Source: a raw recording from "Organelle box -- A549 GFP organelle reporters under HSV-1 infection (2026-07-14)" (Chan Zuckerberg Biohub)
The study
Live A549 human lung adenocarcinoma cells, each well carrying one GFP-tagged organelle marker, are left uninfected or given mCherry-tagged herpes simplex virus 1 (HSV-1) at MOI 3, and imaged on a spinning-disk confocal every 3 h.

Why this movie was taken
It is one of 32 infected fields (wells C6, D6) filmed with this marker, alongside 17 uninfected control fields (wells A6, B6); it was not chosen for what it shows. This field is from well D6. Four panels: top left, GFP-tagged ATP1B3 (plasma membrane marker), a maximum projection that may not span the cells' whole depth; top right, label-free phase reconstructed from brightfield, one plane; bottom left, the virus's mCherry, which reports infected cells by filling them, one plane; bottom right, Hoechst (DNA), one plane. Six frames, at 0, 3, 6, 9, 12 and 15 h after virus was added; 0.351 µm per pixel. Fluorescence is shown with gamma 0.7 at fixed contrast, and the brightest parts can saturate. Bleaching, drift and focus are not corrected. Cells can move, divide or detach unseen between frames.

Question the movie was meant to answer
Do the plasma membrane marker, cell shape, viral mCherry signal and nuclei change over 15 h after HSV-1 is added, and if so when and in which cells?

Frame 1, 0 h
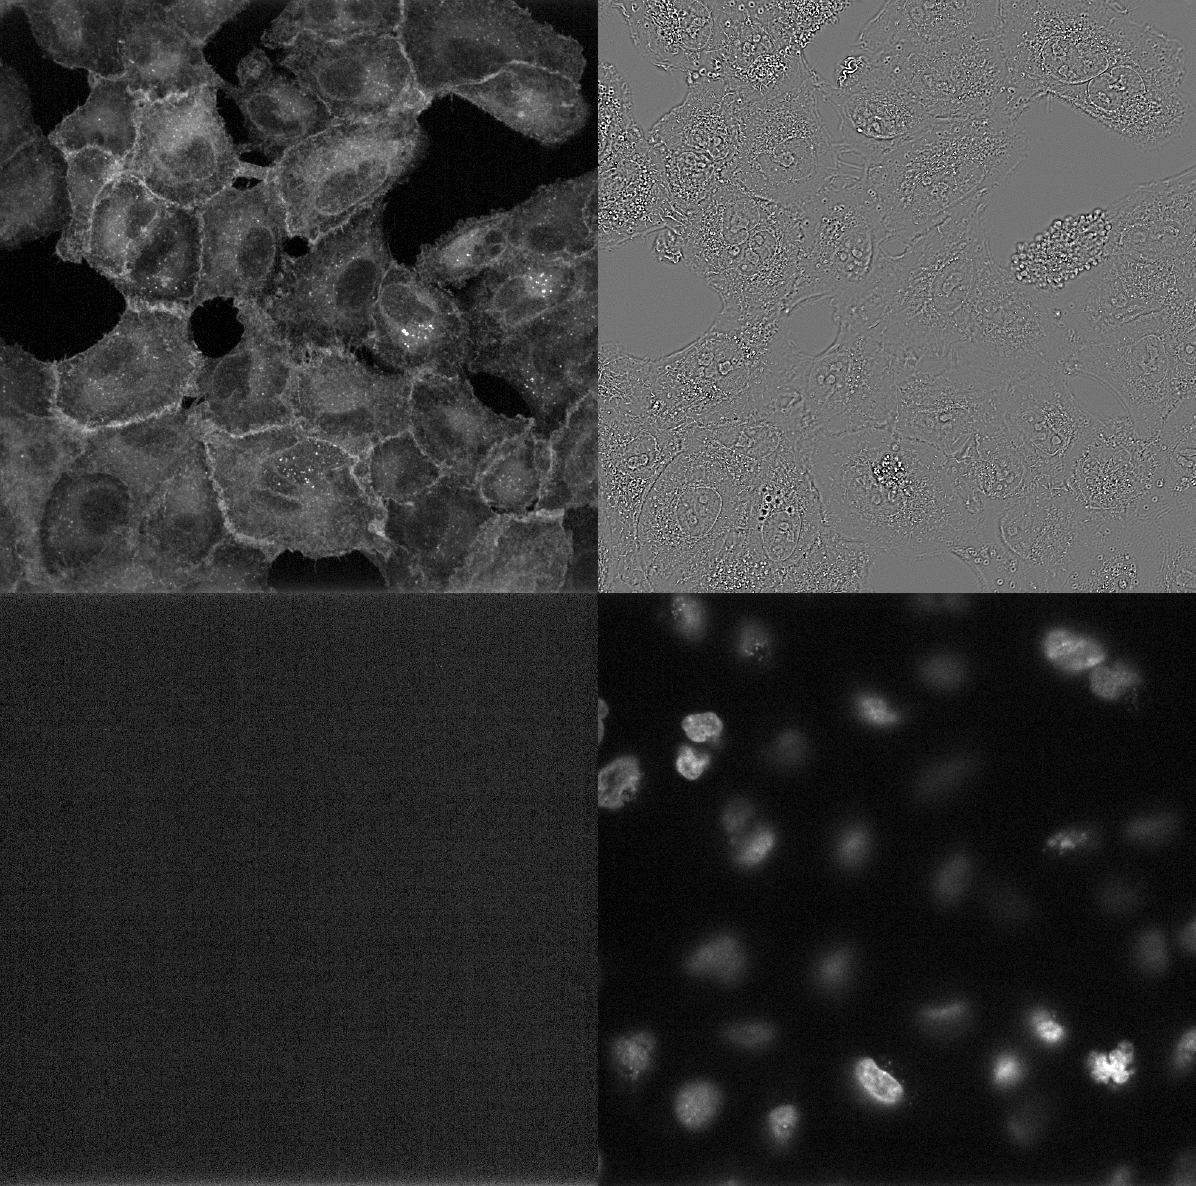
These A549 cells are lung epithelial cells growing as a flat, incomplete sheet. They carry GFP on ATP1B3, the β3 subunit of the Na,K-ATPase, the pump that exports sodium, imports potassium and so sustains ion gradients and cell volume. The subunit is made in the ER, passes through the Golgi and resides at the plasma membrane, so the marker reports both the cell surface and membrane traffic.

From other work, HSV-1 fuses with the host membrane, sends its capsid to the nucleus, replicates its DNA there while displacing host chromatin, and reroutes membranes for envelopment and exit. The experiment asks when this becomes visible, and in which cells.

Now the cells look essentially pre-infection: viral mCherry is only background, as expected before viral genes are expressed. ATP1B3 outlines cell–cell contacts and fringed free edges, with a dimmer haze across cell bodies and darker nuclei. A few cells hold bright puncta near the nucleus, probably endosomes, lysosomes or Golgi-derived carriers. Most cells are well spread, with visible nucleoli.

The population is already uneven. One cell at a free edge is covered in rounded blebs and has clumped DNA, yet ATP1B3 shows it still attached, with an intact edge and bright perinuclear membranes; it is probably stressed, though early death isn't excluded. Another nucleus is strongly lobed. Neither can be credited to the virus this early. Many Hoechst-stained nuclei lie out of the focal plane, so brightness differences need not mean different DNA content.

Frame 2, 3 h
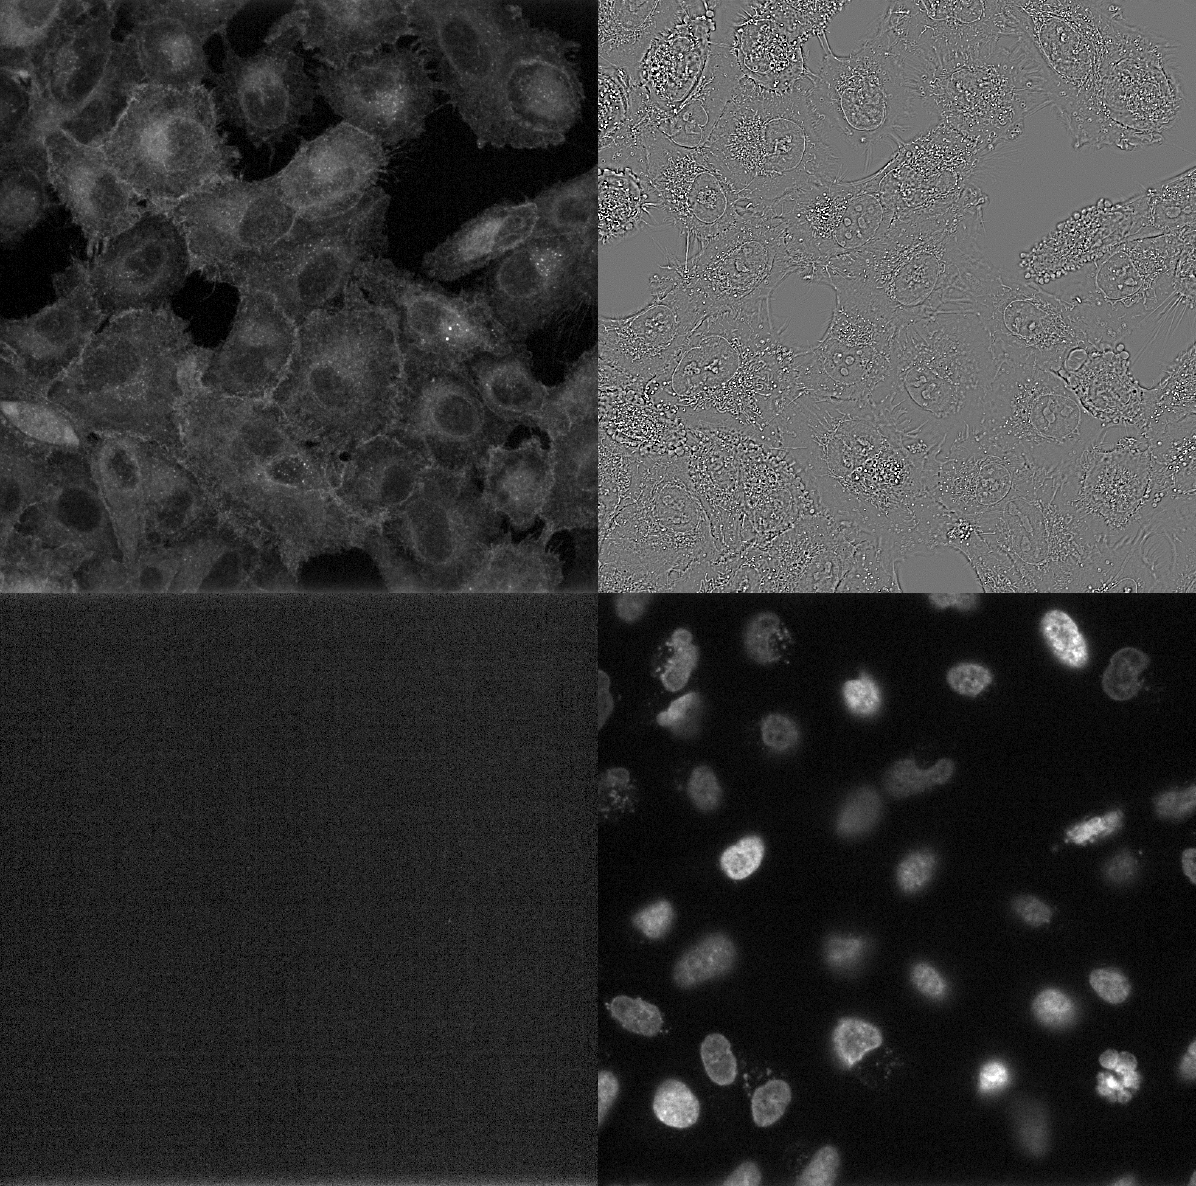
By 3 h no cell shows viral mCherry above background, so infection, if under way, is still below what this reporter can show. From other work, capsids can reach the nucleus and immediate-early genes switch on by now, and fluorescent protein also needs time to build up and mature.

The cells have nevertheless rearranged: neighbours shifted, the sheet's gaps changed shape without growing overall, and many free edges now bear fine spikes, probably filopodia or retraction fibres. Uninfected sheets also show such fringes, so they are not a viral sign in themselves. ATP1B3 is dimmer by about 30%, and its continuous bright contact lines have become thin and patchy. Two uninfected fields lose only about 4–15% over the same interval, so bleaching alone probably doesn't account for the drop; loosened junctions or reduced pump supply could contribute, perhaps as an early effect of virus exposure.

Nuclei look sharper because more lie in focus; most keep ordinary textured chromatin, and the lobed nucleus persists. The blebbing cell has elongated and stays attached along the sheet's edge, which argues against its being in the act of dying.

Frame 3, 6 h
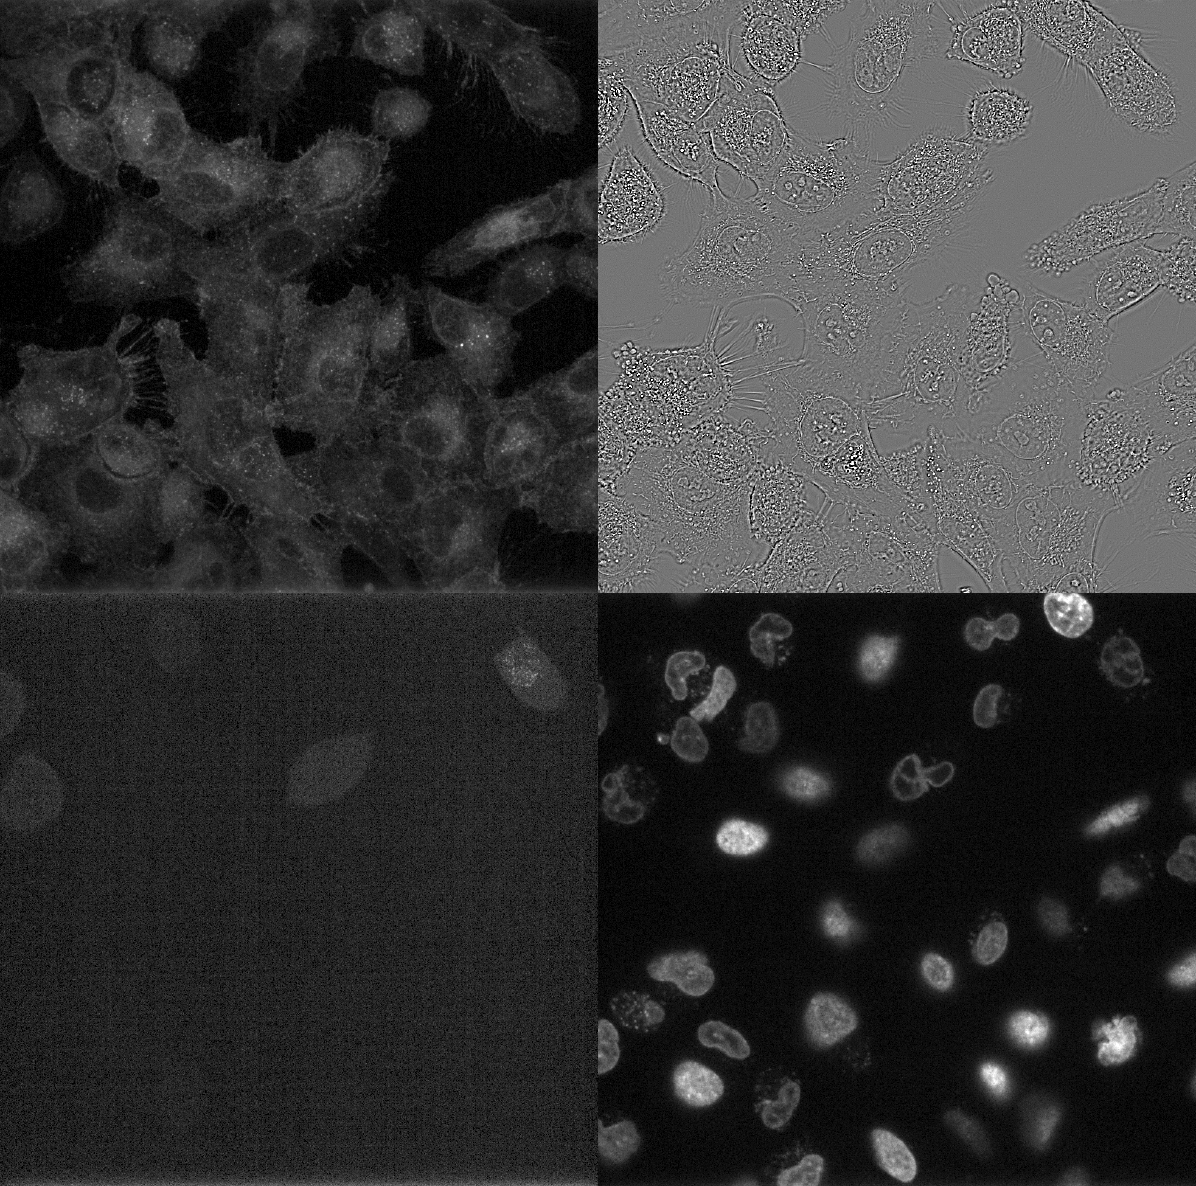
Viral gene expression has now crossed the reporter's threshold in about five cells, which are faintly filled with mCherry, one of them also holding bright specks, perhaps reporter accumulating in vesicles. The rest may be uninfected or simply slower.

In several of these cells Hoechst has thinned inside the nucleus and gathered at its rim. In the lobed nucleus of the central cell, grainy chromatin at 3 h has become an outline with internal partitions around dark spaces. Sharper focus contributes, but hollow domains fit viral replication compartments, which in other cell lines coalesce and push host chromatin to the nuclear edge from about 4 to 8 h [PMC6832731]. The lobing was already present at 3 h, before any reporter, but that nucleus was out of focus at 0 h, so whether it was lobed before infection cannot be told. Some indented, rimmed nuclei lack clear mCherry, so nuclear remodelling may precede detectable reporter.

The sheet's gaps have widened to nearly twice their 3 h area, some cells have become compact or round, and retreating margins trail retraction fibres. ATP1B3 lines fewer contacts continuously and appears more punctate, suggesting junction loss and perhaps internalisation. Cells without visible mCherry retract too, so they are either infected below the reporter's threshold or responding to exposure or to infected neighbours; uninfected sheets close their gaps over the same hours.

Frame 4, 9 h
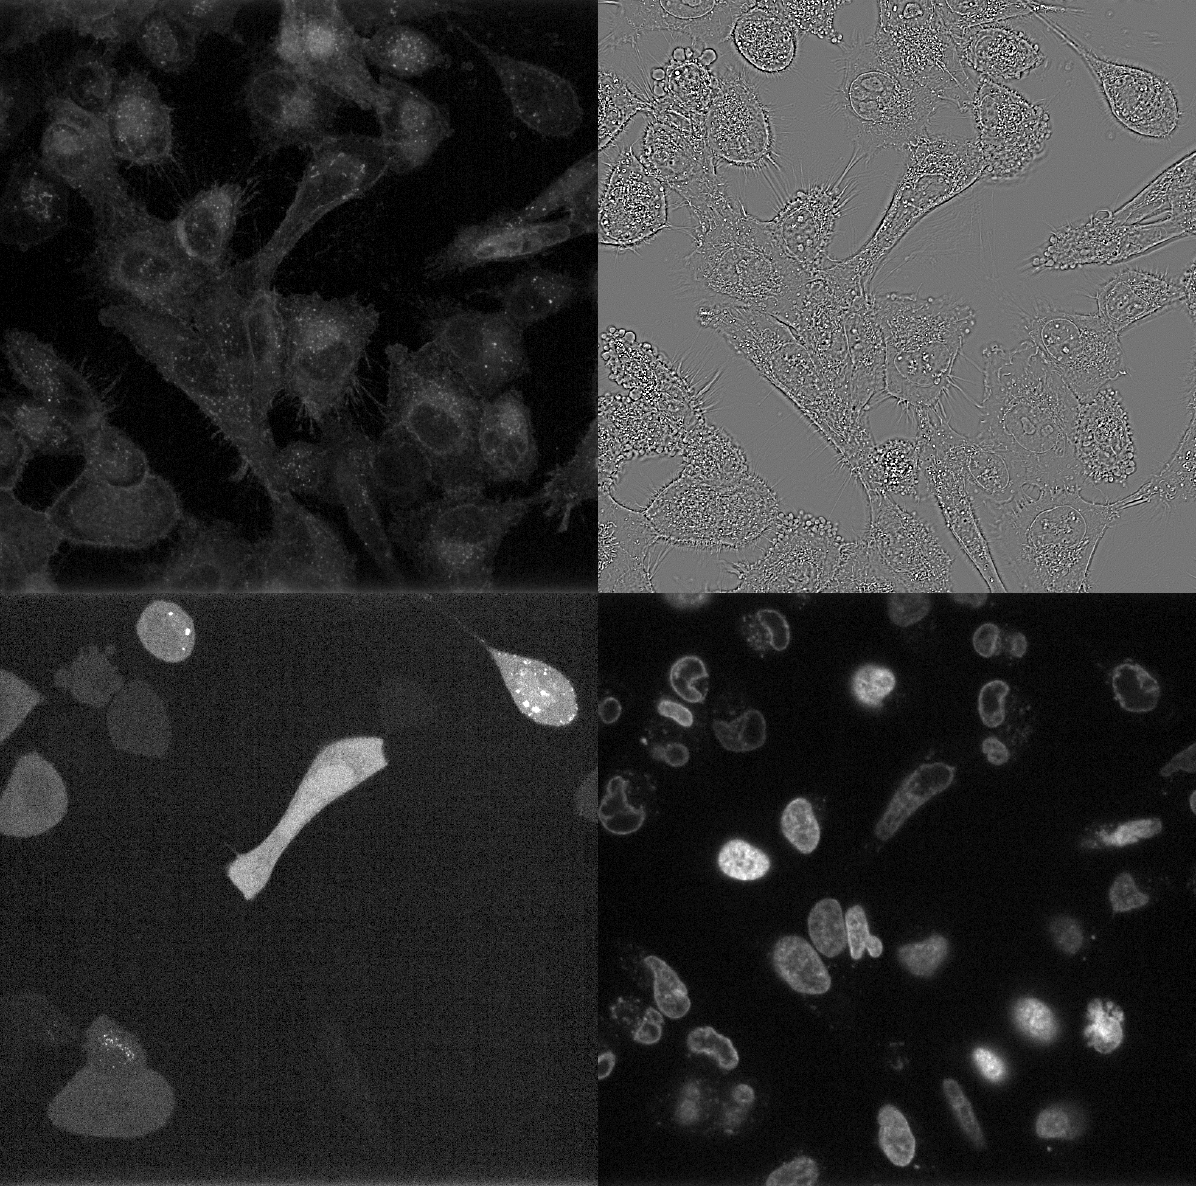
Viral gene expression is accelerating and spreading, but out of step between cells: about fourteen now carry mCherry, some barely above background, and the central spindle-shaped cell has gone from faint to roughly ten times brighter in 3 h. Its reporter also fills an oval overlying the Hoechst-poor part of the nucleus, whose distinct lobes are no longer evident. In the cell near the free edge, the partitioned nucleus has become one large cavity with chromatin clumped at its rim, as expected if replication compartments enlarged and merged.

The rimmed nucleus beside the upper-left gap lacked clear reporter at 6 h, and its blebbing cell is now positive, supporting the idea that nuclear change can come first. Several reporter-negative nuclei keep full, textured chromatin.

The two brightest cells have narrowed, one into a spindle and the other into a teardrop with a thin tail, probably losing adhesion. ATP1B3 persists in both, with perinuclear patches or puncta, but across the field its signal has fallen to about a third of the 0 h level, whereas two uninfected fields keep about four fifths; the pump marker is therefore probably being lost, not only moved. Reporter-negative cells also bleb and retract.

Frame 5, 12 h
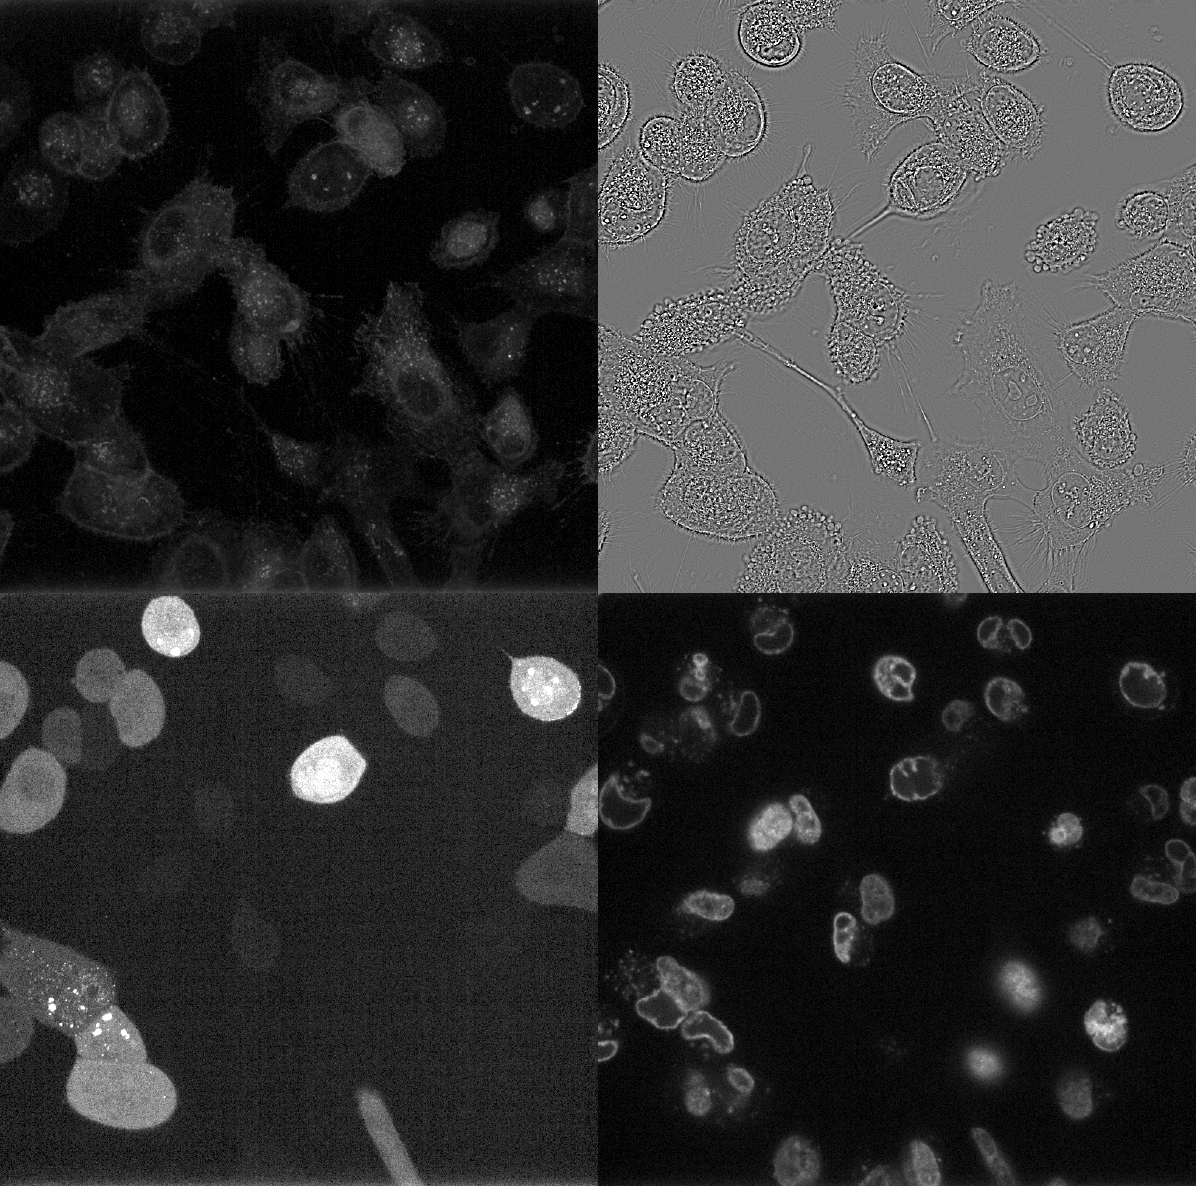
Viral gene expression has reached about 24 cells, up from about fourteen at 9 h, and nearly all cells that were already positive have brightened. The wide range of intensities suggests staggered onset, which in other work exceeds 3 h between cells in a common infection protocol [PMC5671993], though unequal viral dose could also contribute.

The most advanced cells have collapsed in shape: the central spindle has rounded up within 3 h, shrinking its footprint from about 850 to 490 µm² and leaving a thin tether, and the teardrop is now almost spherical. The spindle's reporter looks denser partly because the same cell now covers less area. Its narrow nucleus has become round, with chromatin confined to rim clumps while mCherry fills its interior, consistent with expanded replication compartments. A reporter-negative, ATP1B3-rich neighbour is pressed against it. Near the top, a nucleus with full chromatin at 9 h is now hollowed although its cell barely shows mCherry, again placing remodelling near or before reporter detection.

Both rounded cells keep faint ATP1B3 edges and a few bright puncta, suggesting redistribution, probably into internal membranes. The central sheet has broken into clusters and strands. A still-spread, reporter-negative cell retains nucleoli. The reporter-negative cell that was already blebbing at 0 h has shortened into a compact, blebbing body, so not all shape change begins with infection.

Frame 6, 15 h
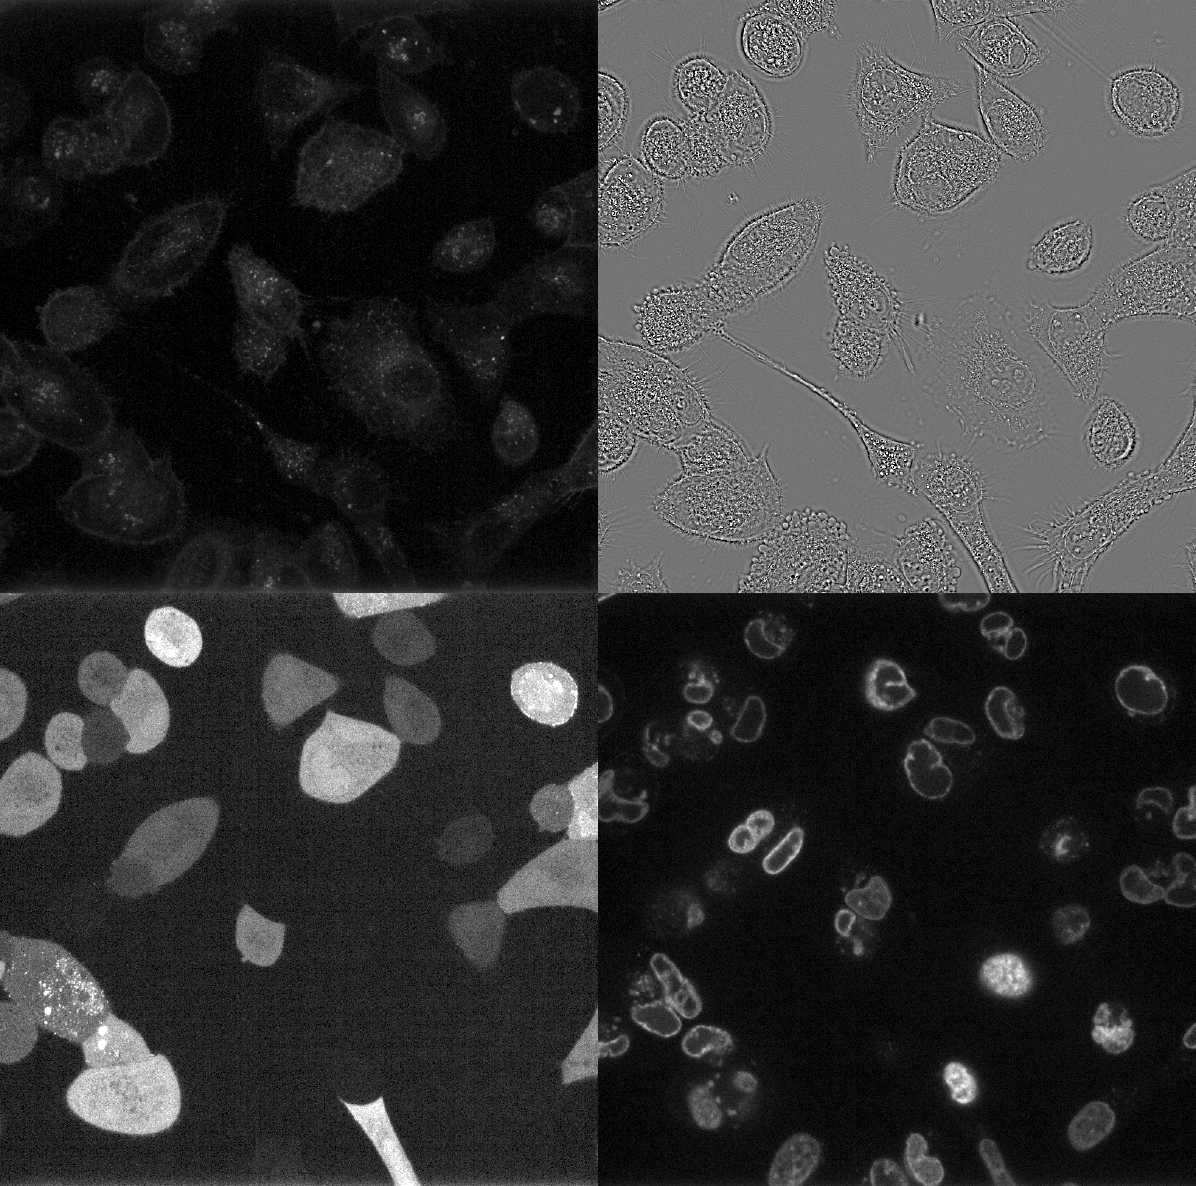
Infection is now visible in most cells: about 30 carry mCherry, up from about 24, though the larger change is strong brightening of cells near threshold at 12 h. The compact, blebbing cell right of centre, which appeared negative at 12 h, is now faintly positive with disrupted chromatin; because it was already blebbing at 0 h, its shape abnormality began before the virus could have acted, and infection may only have added to it.

The rounded former spindle has changed course. It and its reporter-negative, ATP1B3-rich neighbour now appear as one broad body containing two rimmed nuclei. Its footprint has grown from about 490 to 810 µm² and its mCherry is about a third dimmer on average but similar in total, while ATP1B3 is mottled throughout without an internal border. Cell fusion with cytoplasmic mixing is the simplest explanation, as HSV-1 glycoproteins on the cell surface can drive it [PMC8472851], but overlap isn't excluded. A second candidate lies left of centre: two well-filled nuclei, only one in a faintly positive cell at 12 h, are now chromatin rims inside one evenly labelled, lens-shaped body, so their remodelling took 3 h or less. The teardrop stays round, its nuclear chromatin now a thin ring.

ATP1B3 remains as faint outlines and puncta, often perinuclear, without lost contact lines returning. The large spread, reporter-negative cell keeps full chromatin: obvious nuclear change still mostly accompanies visible infection.

